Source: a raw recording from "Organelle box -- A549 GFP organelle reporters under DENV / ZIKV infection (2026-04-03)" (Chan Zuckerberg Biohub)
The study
Live A549 human lung adenocarcinoma cells, each well carrying one GFP-tagged organelle marker, are filmed in 3D on a spinning-disk confocal in two uninfected wells, a Dengue-virus well and a Zika-virus well. The collection allows organelles and cell form to be compared across these conditions.

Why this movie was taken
It is one of 8 fields from the Dengue well, C4, for the RPL36 marker; 9 Zika fields and 17 uninfected fields share its layout and fixed contrast. Left: GFP-tagged RPL36 (ribosome marker), a maximum projection that may not span the whole cell depth, shown with gamma 0.7; the brightest parts can saturate. Right: label-free phase, one plane of the same field. There are only 4 frames, at 0, 6, 12 and 18 h after the first; filming began a few hours after virus was added, exact delay and dose not given. Scale 0.352 µm per pixel. No channel reports which cells are infected. Cells can move, divide or detach unseen between frames. Bleaching, drift and focus are uncorrected. Fields of one well may overlap and are not independent replicates. Nobody chose this field for what it shows, so it may be uneventful.

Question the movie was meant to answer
Do the RPL36 signal, its distribution, or the cells' shape and number change over 18 h in the Dengue well, and does any change differ from the uninfected wells?

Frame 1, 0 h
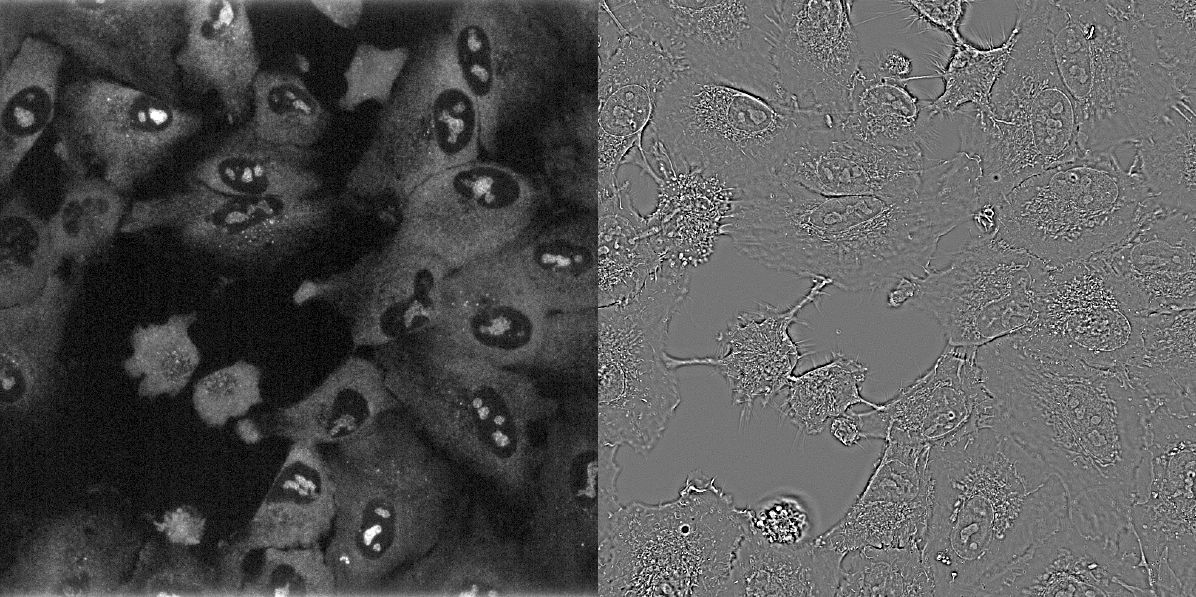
These A549 lung epithelial cells are building ribosomes, and GFP-tagged RPL36 reports both ends of that route. RPL36 is a large-subunit protein: it is made in the cytoplasm, imported into the nucleus, assembled onto pre-rRNA in the nucleolus, and exported within pre-60S particles that mature into translating ribosomes. The frame fits this cycle: most nuclei hold one to four bright, lobed nucleoli in a dark nucleoplasm, where little RPL36 lingers, surrounded by a diffuse ribosome-filled cytoplasm. Signal differs between neighbours, probably through tag expression and cell thickness. Puncta beside one nucleus, in the lower of two closely apposed cells, could be lysosomes or tag aggregates; the marker cannot say.

Dengue's positive-strand RNA must be translated by these same ribosomes, on ER membranes, and in other work infection represses host translation, in A549 cells too (PMC5225315). The experiment asks whether nucleoli, the ribosome pool or cell survival then shift.

At this point most cells are flat and spread in a sheet around an open gap. Two contracted, spiky cells of similar size sit side by side in the gap, held by thin processes. Instead of nucleoli, each has a round cluster of fine RPL36 puncta where the nucleus should be. They are probably sisters just out of mitosis, since nucleoli are known to reform from small prenucleolar bodies (PMC5023730); a projection that misses part of their depth is the alternative. A rounded, granular cell about 16 µm across at the gap's lower edge may be dying. None of this identifies infection: contracted pairs without nucleoli also occur in uninfected fields, and one dying cell proves nothing.

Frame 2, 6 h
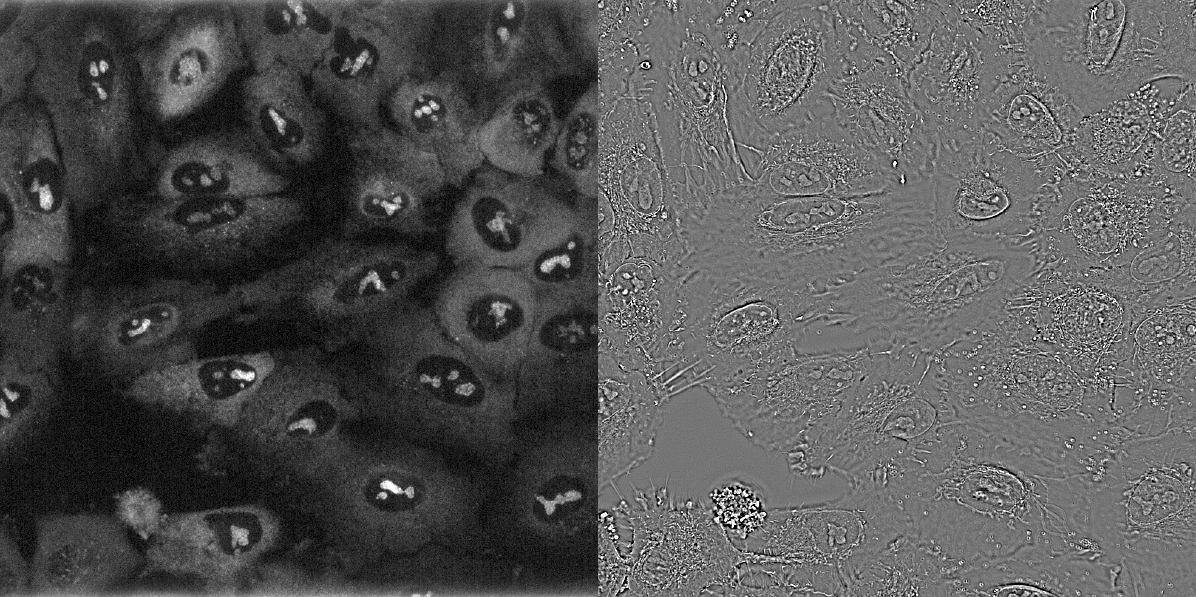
The A549 cells have closed most of the open gap by spreading and crawling into it, while their ribosome production stays recognisable. Bare ground shrinks from roughly 13% to 5% of the field, thin, fibrous sheets now cross the space, and two nuclei with distinct nucleoli lie where the two contracted cells were. Those cells have probably flattened and rebuilt their nucleoli as sister cells entering G1, so they were not dying; with six hours unseen, migrating neighbours could still have replaced them. Two neighbouring nuclei at the far side of the sheet now hold many small RPL36 bodies instead of a few large nucleoli, as if they too had divided recently. Division therefore probably adds to the greater number of nuclei in view, alongside migration and a small field shift.

Elsewhere RPL36 remains concentrated in nucleoli and diffuse in cytoplasm, with no general nucleolar breakup or loss. The closely apposed pair of cells persists, with dimmer nucleoli, whereas several other nucleoli are bright. The fainter cytoplasm in spread cells could reflect thinning, bleaching or focus rather than fewer ribosomes.

The rounded, granular cell beside the remaining gap has not re-spread and keeps its size and RPL36 signal, strengthening the case that it is dying or dead. The monolayer is otherwise intact, which neither shows nor excludes dengue infection.

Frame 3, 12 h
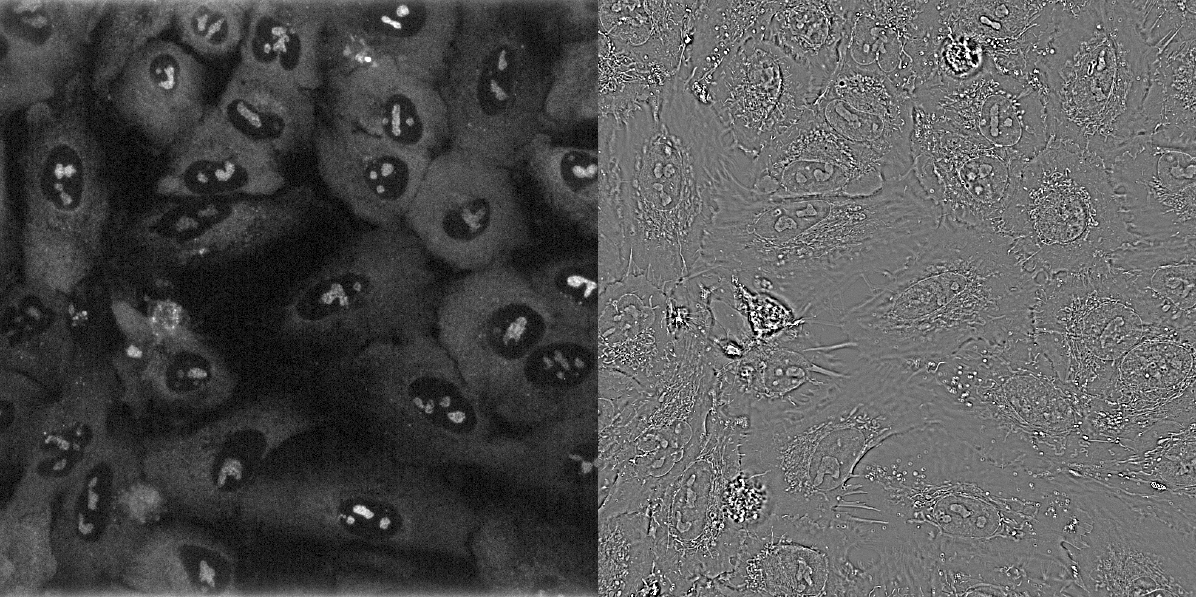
At least two compact, granular bodies have appeared in the sheet, suggesting that individual cells are dying while most neighbours keep building ribosomes. One is an angular, phase-dense body at left centre holding clustered RPL36 puncta, with smaller RPL36-positive pieces nearby. It lies close to where a spread cell with bright nucleoli was, and that cell is no longer recognisable. Shrinkage and fragmentation would fit apoptosis, but debris settling from elsewhere is possible. The second is a rounded body near the top with scattered puncta. Dengue could cause such deaths, as could ordinary culture turnover; only the uninfected fields can separate them.

The earlier rounded, granular cell persists without re-spreading, so it is probably dead. Neighbours with intact nucleoli now surround it, having moved into the former gap. Elsewhere, nucleoli remain compact in dark nucleoplasm, giving no sign of general nucleolar stress or of a halt in ribosome assembly, although RPL36 location does not measure production or translation.

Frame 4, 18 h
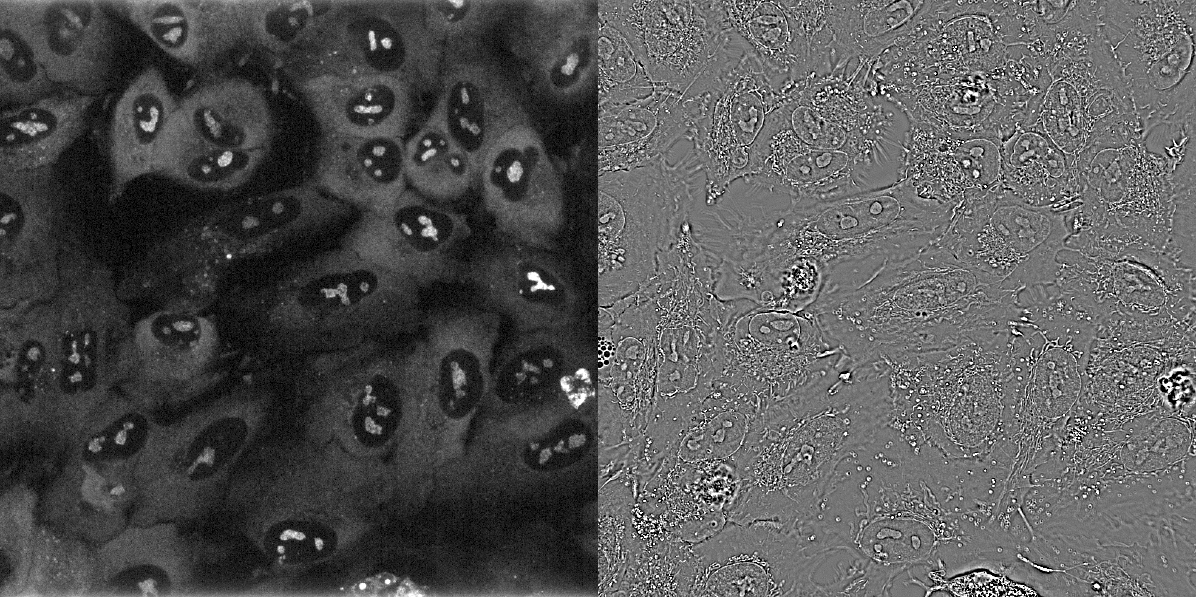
Three neighbouring A549 cells, one of them from the apposed pair, have drawn into a compact island, while cells elsewhere stay spread, so the sheet is rearranging and not simply closing. Their hook-, rod- and lobe-shaped nucleoli let them be followed. Spacing between their nuclei falls from about 24-42 to 12-31 µm, and bare ground crossed by fine retraction fibres borders the group. Contractility or weakened substrate adhesion could do this. Cytoplasmic RPL36 clearly brightens in only one of the three, probably because that cell thickened. Their intact nucleoli argue against advanced death.

The apposed pair has parted, its nuclei now about 26 µm apart instead of 17. The partner left behind has changed inside: its two lobed, dim nucleoli are now smaller and rounder, about half their 12 h area, and its RPL36 puncta are scattered through thin cytoplasm. In other work nucleoli become round and condensed when RNA polymerase I is blocked (PMC10513380), so this cell may be making less rRNA, although a change of nuclear depth or tilt could contribute.

The angular body is probably now the rounded granular one nearby, with only faint RPL36 puncta, as if the remnant were losing protein or being cleared. The two older rounded bodies persist. Two bright, phase-dense bodies now lie at the field's margins, probably dying cells or debris, though either could have drifted in.

Most nucleoli remain compact, so 18 h brings scattered probable deaths without a sheet-wide RPL36 change. No body in this field is marked as infected, so dengue remains only a candidate cause.

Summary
A549 cells make RPL36 in the cytoplasm, import it into the nucleus and build it into pre-60S particles in the nucleolus, then export these to the cytoplasm, where they mature and translate. The general pattern here, bright nucleoli in dark nucleoplasm with diffuse cytoplasmic signal, fits that cycle at every time point, although it measures location and not production rate. At 0 h the cells bordered an open gap that held two contracted, attached cells with fine nuclear RPL36 puncta, probably sisters just out of mitosis; a rounded, granular body lay at its edge. By 6 h cells had spread into most of the gap, nucleolus-bearing cells occupied the contracted pair's position, and two other nuclei with many small RPL36 bodies suggested another recent division. By 12 h neighbours surrounded the granular body, and new compact bodies suggested scattered deaths. By 18 h three neighbouring cells had drawn into a compact island with intact nucleoli, a cell parted from them had smaller, rounder nucleoli, and two bright, phase-dense bodies lay at the margins. Most cells remained spread, with compact nucleoli.

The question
This movie answers partly. From 0 to 18 h, RPL36 distribution shows no sheet-wide change: nucleolar concentration and dark nucleoplasm persist in all four frames. The field's median RPL36 signal stays within about 4%. It rose about 1.5- to 4-fold in three uninfected fields and about 1.5-fold in two other Dengue fields, but those fields also filled in, most of them from much more bare ground, so this is not evidence of fewer ribosomes per cell; bleaching, focus and thickness are also uncorrected. Cell shape changes by spreading at 6 h and local contraction at 18 h. More nuclei are in view after 0 h, with probable divisions contributing besides migration and field shift.

The clearest difference from the controls is in probable deaths. Rounded or angular phase-dense, granular remnants appear in this field and in both other Dengue fields examined, mainly at 12 and 18 h, whereas none was found in the three uninfected fields at any time. The other two Dengue fields also hold a few cells packed with honeycomb-like vacuoles at 18 h, unlike any cell seen in the uninfected fields. Contracted, probably post-mitotic cells and gap closure occur in both conditions. This suggests more death in the Dengue well, but with one Dengue well, a few fields per condition that may overlap, and infected cells unmarked, it does not prove that the virus caused it. Lack of a nucleolar change could also mean few cells are infected.

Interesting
1. One cell of the apposed pair probably persists throughout with dim nucleoli and RPL36 puncta outside the nucleus. Its nucleolar area is about 25-28 µm² until 12 h and about 14 µm² at 18 h, when the nucleoli look rounder; the former partner's nucleoli keep about 20 µm² and stay bright. Bleaching alone would not spare the partner. This resembles reduced RNA polymerase I activity, which makes nucleoli round and condensed in other work (PMC10513380), but focus or tilt could mimic some of it. Low to moderate confidence; test with an EU pulse for new rRNA, LAMP1 and dengue dsRNA or NS3 staining.

2. At 18 h the pair's other cell probably belongs to the compact island, and the former partners' nuclei have moved from about 17 to 26 µm apart with bare space between the cells. Adhesion may be failing selectively while the island cells' nucleoli stay intact. The separation is moderately certain, its cause is not; test with shorter intervals, E-cadherin and paxillin markers, and later infection staining.

3. Granular remnants lose RPL36 signal with age. The oldest body keeps a diameter of about 16-17 µm while its mean signal falls by about 30% over 18 h; the two bodies new at 12 h lose about 40-60% by 18 h, if correctly followed. The body newly seen at 18 h is much brighter. Protein leakage, degradation or engulfment by neighbours could do this. Moderate confidence in fading, low in engulfment; test with full z-stacks, annexin V and a pH-sensitive dye, checking autofluorescence.

